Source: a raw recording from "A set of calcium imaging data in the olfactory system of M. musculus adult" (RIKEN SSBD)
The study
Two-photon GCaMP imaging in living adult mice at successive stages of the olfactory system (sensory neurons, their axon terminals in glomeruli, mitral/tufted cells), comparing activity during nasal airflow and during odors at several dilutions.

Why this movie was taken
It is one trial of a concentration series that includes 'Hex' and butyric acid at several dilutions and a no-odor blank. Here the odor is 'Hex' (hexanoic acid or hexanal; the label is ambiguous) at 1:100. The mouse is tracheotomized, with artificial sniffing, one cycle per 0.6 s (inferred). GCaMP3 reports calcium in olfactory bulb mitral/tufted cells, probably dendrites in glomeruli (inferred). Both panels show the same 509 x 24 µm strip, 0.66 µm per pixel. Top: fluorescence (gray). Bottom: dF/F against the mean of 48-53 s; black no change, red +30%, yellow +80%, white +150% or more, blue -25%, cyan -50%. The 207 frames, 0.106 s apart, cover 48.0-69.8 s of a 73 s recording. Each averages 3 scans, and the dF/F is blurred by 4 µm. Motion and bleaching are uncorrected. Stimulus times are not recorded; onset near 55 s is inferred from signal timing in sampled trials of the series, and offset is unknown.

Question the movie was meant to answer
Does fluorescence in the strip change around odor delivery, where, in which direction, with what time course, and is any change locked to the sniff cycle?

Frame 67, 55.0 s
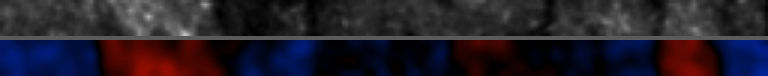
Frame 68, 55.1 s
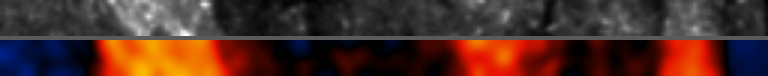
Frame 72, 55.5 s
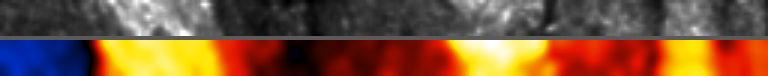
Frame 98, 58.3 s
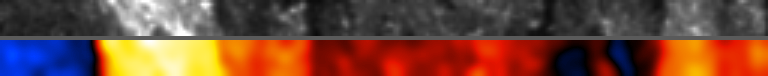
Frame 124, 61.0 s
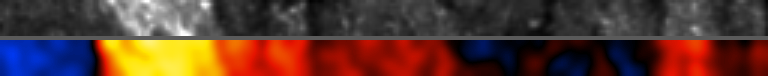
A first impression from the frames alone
Glomeruli are retimed in opposite directions within the sniff during odor, though both start responding together. The far patch trails the brightest patch by about 0.06 s before odor, by about 0.25 s from roughly 56 s, and by about 0.1 s after 62.4 s. The brightest patch moves earlier in the cycle while the far patch moves later, so one timing error cannot explain it. Yet both leave baseline in the same frame at 55.0 s and are at about 55% and 36% at 55.1 s. A fixed difference in receptor or axon delay should also appear at onset, so the large lag probably develops during stimulation, through adaptation or local inhibition.

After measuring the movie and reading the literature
Strong odor retimes two glomeruli in opposite directions
In one trial with the strongest of three odor doses, one patch of a mouse's olfactory bulb peaked earlier in each artificial sniff and another peaked later; at the two weaker doses the first patch moved earlier by the same amount but the second did not move later.

The retiming is real in this trial but opposite movement occurs in 1 of 4 odor movies, with no same-dose repeat, and its cause is untested. Before odor, both patches brighten once per artificial sniff, the far patch 0.06 s behind the bright one. During Hex 1:100 the bright patch moves 0.08 s earlier and the far patch 0.12 s later; the lag is 0.256±0.007 s, then 0.08 s afterwards. It exceeds 0.15 s in 8 of 8 odor cycles and in 0 of 23 others in this movie. It does not depend on detrending, appears in every quarter of both patches, survives surround subtraction and is not motion. Averaging three scans returns simulated lags correctly, and an indicator model with fixed input timing shifts phase by at most 0.02 s.

Both patches reach half of their first plateau within 0.03 s of each other in 3 of 3 Hex trials, while the same measure finds 0.23 s for butyric acid. The peak lag then goes 0.05, 0.14, 0.23, 0.24 s. Against a simulated lag fixed from onset, the first value is uninformative, the second falls clearly short and the third agrees. Development during stimulation is thus supported over about two sniffs only.

Across Hex 1:100, 1:900 and 1:8100 the bright patch advances by 0.078, 0.080 and 0.080 s; the far patch shifts by +0.116, -0.028 and -0.197 s. The lag during odor is 0.256, 0.138 and 0.071 s. A region beside the far patch shows the same order; the blank shows no phase change. Dose dependence is likely but unproven: one trial per dose, dose runs with file number, and the far patch's resting lag varies. Large lags also occur without odor, in 30 of 31 blank cycles.

Receptor neurons may adapt or be blocked when odor is strongest in the sniff, or early-cycle inhibition may remove the first part of the response; these are mathematically equivalent here. A fixed-phase odor component mixed with the airflow rhythm also remains possible.

Odor-evoked phase shifts are known: graded advances in mitral cells, dose-dependent input dynamics, adaptation delays of tens of milliseconds at most, and, nearest, invariant early but concentration-dependent late responses. The likely source paper could not be opened; its concentration-invariance claim is remembered, not checked. What is left as new is one patch delayed in one trial, a possible exception to invariance.

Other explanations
1. GCaMP3 kinetics or saturation (about 3%). For: large signals. Against: the far patch reached a larger dF/F at 1:900 (1.90) than at 1:100 (1.08) without delay; in simulation fixed drive timing shifts by at most 0.008 s, and decay of 0.4 to 2 s by 0.018 s.

2. Trend, period, averaging or common timing error (about 2%). Against: stable across trends, opposite signs, flat blank; simulated 3-scan averaging returns lags of 0.06 and 0.256 s as 0.054 and 0.250.

3. Motion, focus or spill (about 5%). For: region x 560-650 is delayed even more. Against: negligible locked motion; delay kept after surround subtraction and in all quarters. Depth defocus is not testable.

4. Fixed-phase odor component summed with the airflow component, without adaptation (about 30%). For: the build-up differs from a fixed lag only over about two sniffs, and odor arriving mid-cycle could hide a fixed difference at onset. Against: the added far component trails the bright one by 0.41 s at 1:100 but by 0.14 and 0.08 s at weaker doses.

5. Trial order, drift of state or carry-over instead of dose (about 30%). For: pre-odor lag is 0.062 to 0.199 s across the Hex and blank trials. Against: within this trial the lag rises and falls with odor. This rival attacks the dose dependence, not the observation.

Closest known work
Nearest paper opened: PMC12236928 (opened). Same: early-activated channels are concentration invariant, later ones vary with concentration, with inhibition following early glomeruli. Differs: awake mice, first-sniff latency, not steady phase.

PMC7378796 (opened): putative mitral cells advance with odor (268.6 to 206.7 ms), putative tufted cells do not. Same: odor advance; differs: no delay of another glomerulus.

PMC8059884 (opened): concentration and repeated inhalation change glutamate input dynamics per glomerulus. Differs: amplitude, not opposite phase, in the passages read.

PMC4672005 (opened): adaptation delays mitral/tufted excitation (4.1 ms median, 15-24 ms for sharp responses). This partly speaks against adaptation alone, since 0.116 s is several times larger, and there higher dose advances responses.

PMC6597857 (opened): mitral/tufted imaging under artificial inhalation; no phase-shift passage found.

Iwata et al. 2017: not opened; probably the same data.

Left as new: in one trial, one patch delayed by 0.12 s while another keeps the 0.08 s advance it shows at all three doses.

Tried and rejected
Trend and harmonic changes, period 0.600 versus 0.5985 s, quarter splits, surround subtraction, motion, clipping, duplicates, indicator simulation and 3-scan averaging: none removes the lag change.

Rejected as evidence: the sliding-window ramp before 55.8 s and the first peak lag of 0.05 s, because a fixed lag gives both. The third peak lag (0.23 s) also fits the null.

Rejected as general: opposite retiming, seen in 1 of 4 odor movies.

Measurements against the reading: far shift -0.028 and -0.197 s at weaker Hex, -0.038 s for butyric acid; at 1:900 the far patch reaches a lag above 0.15 s in only 3 of 8 odor cycles; lags above 0.15 s also occur without odor, in 9 of 11 pre-odor cycles at 1:8100, 9 of 11 for butyric acid, 12 of 12 after it, and 30 of 31 in the blank. So a large lag as such is not odor-specific; its rise and fall with odor in this trial is.

